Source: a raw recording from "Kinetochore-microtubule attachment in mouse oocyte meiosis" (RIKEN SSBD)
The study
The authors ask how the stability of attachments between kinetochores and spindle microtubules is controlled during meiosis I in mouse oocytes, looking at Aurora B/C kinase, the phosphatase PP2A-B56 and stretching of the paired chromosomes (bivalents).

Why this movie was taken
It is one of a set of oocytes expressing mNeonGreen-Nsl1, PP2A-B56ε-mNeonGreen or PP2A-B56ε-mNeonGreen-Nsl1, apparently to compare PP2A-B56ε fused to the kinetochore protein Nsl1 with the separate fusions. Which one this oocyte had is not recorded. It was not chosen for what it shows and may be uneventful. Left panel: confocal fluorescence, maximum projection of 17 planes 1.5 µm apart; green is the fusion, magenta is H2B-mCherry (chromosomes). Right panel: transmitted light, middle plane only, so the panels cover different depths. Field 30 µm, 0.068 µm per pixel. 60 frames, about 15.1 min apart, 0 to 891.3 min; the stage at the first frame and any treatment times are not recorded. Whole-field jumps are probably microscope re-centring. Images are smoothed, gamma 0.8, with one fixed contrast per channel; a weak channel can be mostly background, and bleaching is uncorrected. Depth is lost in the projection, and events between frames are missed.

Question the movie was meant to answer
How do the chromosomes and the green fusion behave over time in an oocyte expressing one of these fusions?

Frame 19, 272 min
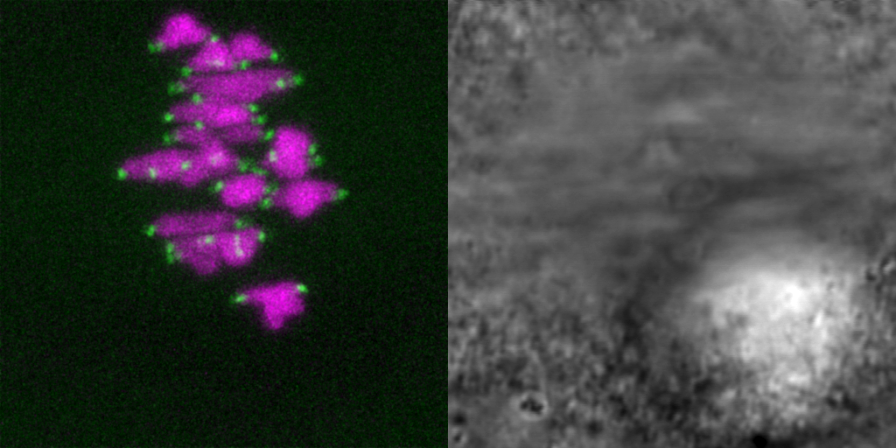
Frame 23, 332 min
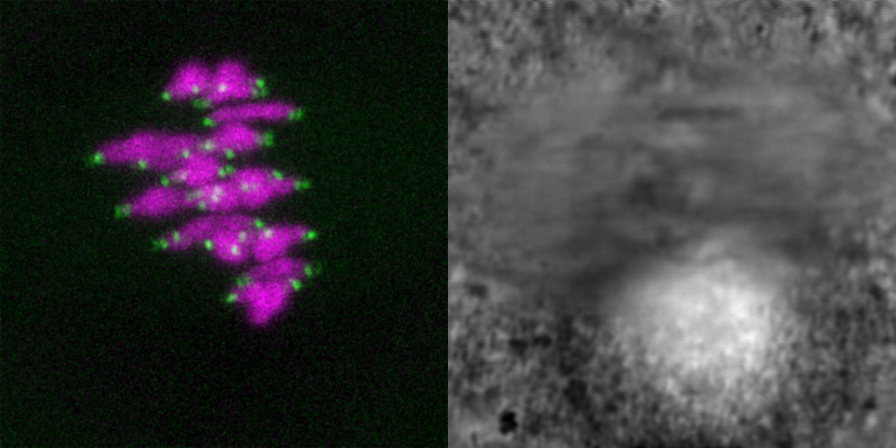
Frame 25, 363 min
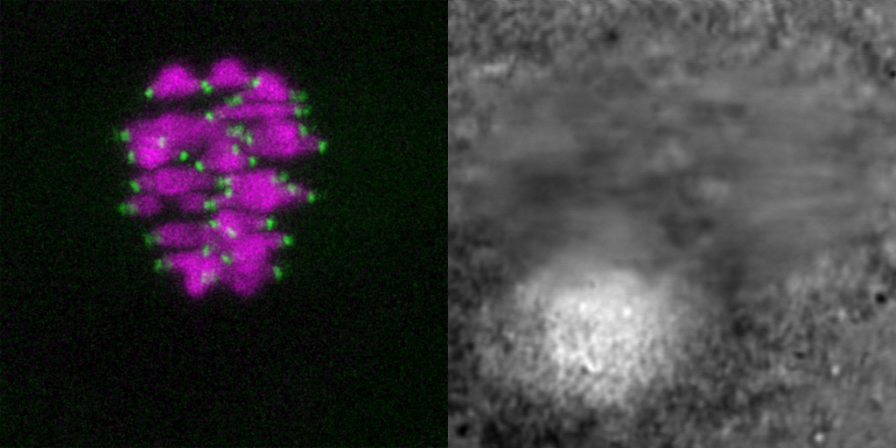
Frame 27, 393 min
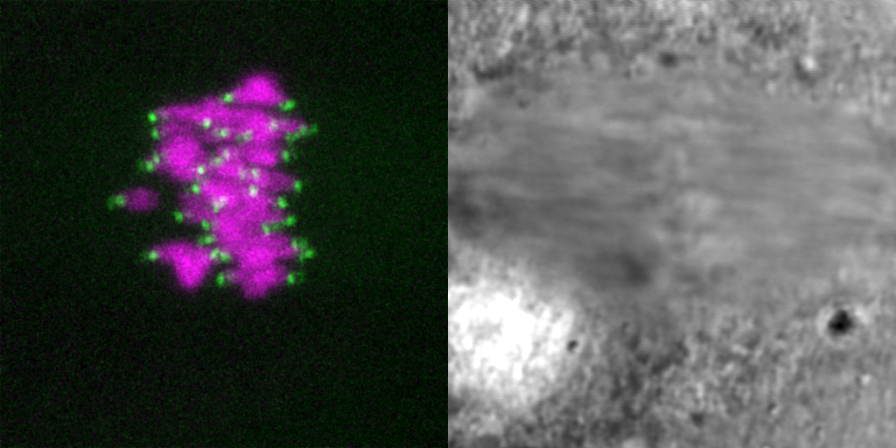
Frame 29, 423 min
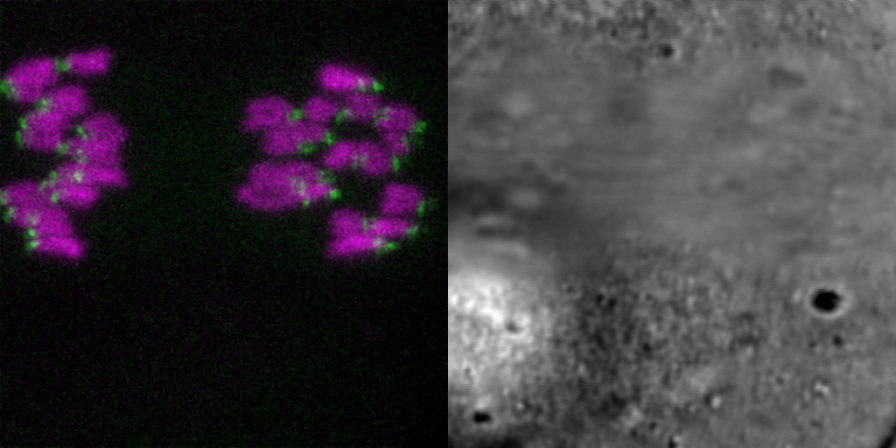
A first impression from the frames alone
Spindle travels along its own axis while bivalent alignment breaks down. The notes treat the loss of alignment as a purely internal imbalance, but the spindle also appears to be migrating. With the chromosomes kept near mid-field, the bright round body passes from the leading side to the trailing side of the chromosome group between 272 and 393 min. This is a relative shift of roughly 15-20 µm along the spindle axis, fastest around 332-378 min. A dark droplet near the cortex drifts the same way from 378 min. The direction is toward the side where the polar body later forms. Mouse oocyte spindles are known to migrate to the cortex. What deserves a look is the overlap in time: bivalents are best aligned at 302 min, spread and form two staggered columns at 317-363 min as travel speeds up, and close up by 393 min. I infer that drag or unequal pole forces during migration could disturb the balance of pulls. The round body could itself move, so the speed is only approximate.

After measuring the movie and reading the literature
Chromosome plate loosens while egg spindle travels outward
In one of three mouse eggs examined, the row of paired chromosomes became about 40% wider as the spindle apparently sped up towards the cell edge and narrowed as it slowed, but the two other eggs did not show that link, so its cause is untested.

First, what is missing: the claim that travel disturbs alignment needs repeats, a direct measure of spindle displacement and a block of migration. The repeats came out against it (0 of 2 testable oocytes), displacement could not be measured directly, and a block cannot be done here.

A mouse oocyte moves its first meiotic spindle to the cortex while lining up its chromosome pairs. In the main movie a bright round body shifts about 20 µm past the chromosomes along the spindle axis between 272 and 408 min, fastest at 332-378 min. Meanwhile the band widens from 2.12 to 3.01 µm SD (302-378 min), then partly narrows to 2.44 µm at 393 min. Tilt removal, four thresholds and kinetochore spots agree.

The motion is very likely mostly spindle migration: it points towards the later polar body and its mean of 0.185 µm/min lies within published control speeds. But one body serves as landmark. The dark droplet shifts less than the body, granule matching failed, and in L4 the cell-edge distance stays flat late on while the body still moves about 3 µm. The body may partly move itself.

Timing within this oocyte favours the first reader more than I first allowed. At 272-408 min width rises and falls with speed (rho 0.97, 9 steps). Yet this is one hump against another in a window chosen for the event, with shift-test p about 0.11. Over 196-408 min the correlation is 0.19.

The other oocytes do not support it. L4 speeds up from 0.2 to 2.4-2.6 µm per frame at 438-483 min without widening, and tightens overall during about 26 µm of transit, though a short stretch gives rho 0.77 (n=6). L13 goes 2.9, 2.3, 3.3, 2.8 µm at steady speed, and narrows when travel begins. L23 was not testable. Plate width therefore also fluctuates without acceleration, as unstable attachments would allow (abstract).

Could the data handling produce this? Smoothing, gamma and projection can blur width, and plate rotation in depth is not excluded. Thresholds and kinetochore spots make a display artefact unlikely. The transmitted panel is one plane, so the out-of-focus body's position is approximate; 15 min sampling hides faster oscillation.

The nearest paper opened, PMC7125192, shows that cutting actin between pole and cortex narrows the control plate, but also that oocytes without migration align normally and that 15-21% of controls are imperfectly aligned. What remains new is one natural widening that follows apparent speed in 1 of 3 side-on oocytes. The source paper itself could not be read.

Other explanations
A. Migration forces spread the plate (first reader); about 25-30% in this oocyte. For: width rises with acceleration and falls with slowing, rho 0.97 and 0.95 at 272-408 min. Cutting actin between pole and cortex shrinks the control metaphase I plate. In L4 at 438-529 min speed against width is 0.77 (n=6, p 0.17). Against: 0 of 2 other testable oocytes show it. In L4, steps jump from 0.2 to 2.4-2.6 µm at 438-483 min and width does not grow (2.77 -> 2.70 µm). L13 changes width without a matching speed change. In the main movie before 272 min, width was larger (about 2.9-3.8 µm) at low speed. Fmn2-null oocytes, with no migration, align normally, which shows migration is not needed for alignment but does not exclude this rival.

B. The round body (oil or lipid drop; identity inferred) moves itself or pushes bivalents; about 10% for the broadening. For: it overlaps the lower bivalents at 302-347 min. Against: upper rows away from it also spread; in L4 it overlies the chromosomes in projection while alignment improves overall. Some self-movement is likely.

C. Imaging artefact; about 5%. See full report. Tilt, threshold and kinetochore checks are against it; rotation in depth is not excluded.

D. Early homologue separation; under 5%. Bivalents stay stretched until 408 min and the band narrows before anaphase at 423.

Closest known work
PMC7125192 (opened; Nat Commun 2020): closest. Cutting the actin network between spindle pole and cortex 6.5 h after nuclear envelope breakdown narrows the metaphase I plate in controls; at 3 h it has no effect. 15-21% of control oocytes have misaligned chromosomes 30 min before anaphase. Same: forces that move the spindle reach the chromosomes and alter plate width. Differs: shown by cutting, not by natural speed over time; the authors judge reduced force unlikely to be the main cause of misalignment, and Fmn2-null oocytes align normally. Left as new: only a natural, reversible widening following apparent speed, in 1 of 3 side-on oocytes.

PMC8077531 (opened): plate bounding box 30 min before anaphase and straight migration along the long axis; no time coupling.

PMC3128265 (opened): control migration speeds 0.20 ± 0.06 and 0.11 ± 0.05 µm/min; no plate width in the passages read.

PMC6959240 (opened): formin-2 and organelle-based migration; no plate-width link in the passages read.

PMC6168559 (opened): migration before and after anaphase onset.

PMC12457643 (opened): chromosome oscillations stronger in the inner spindle, a migration-free source of fluctuation.

PMC7363986 (opened): cites the source on unstable attachments.

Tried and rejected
Granule block matching for cytoplasmic flow: no usable peaks, and no positive control. Green background as cell edge in the main movie: no edge before 438 min. Cell-edge distance in L4: unreliable before about 514 min, then flat at 14-16 µm, so it does not confirm migration. Automatic body detection in L13 failed; positions were read by hand from a check and fed to a check, so L13 speeds are approximate. Dark droplet at 363 and 378 min: not safely the same object. Per-frame axis at 408 min gives 2.85 µm against 2.47 with a fixed axis. My first statement that speed and width are unrelated in the main movie mixed prometaphase with metaphase; it is narrowed after a check. No bivalent tracks were made.

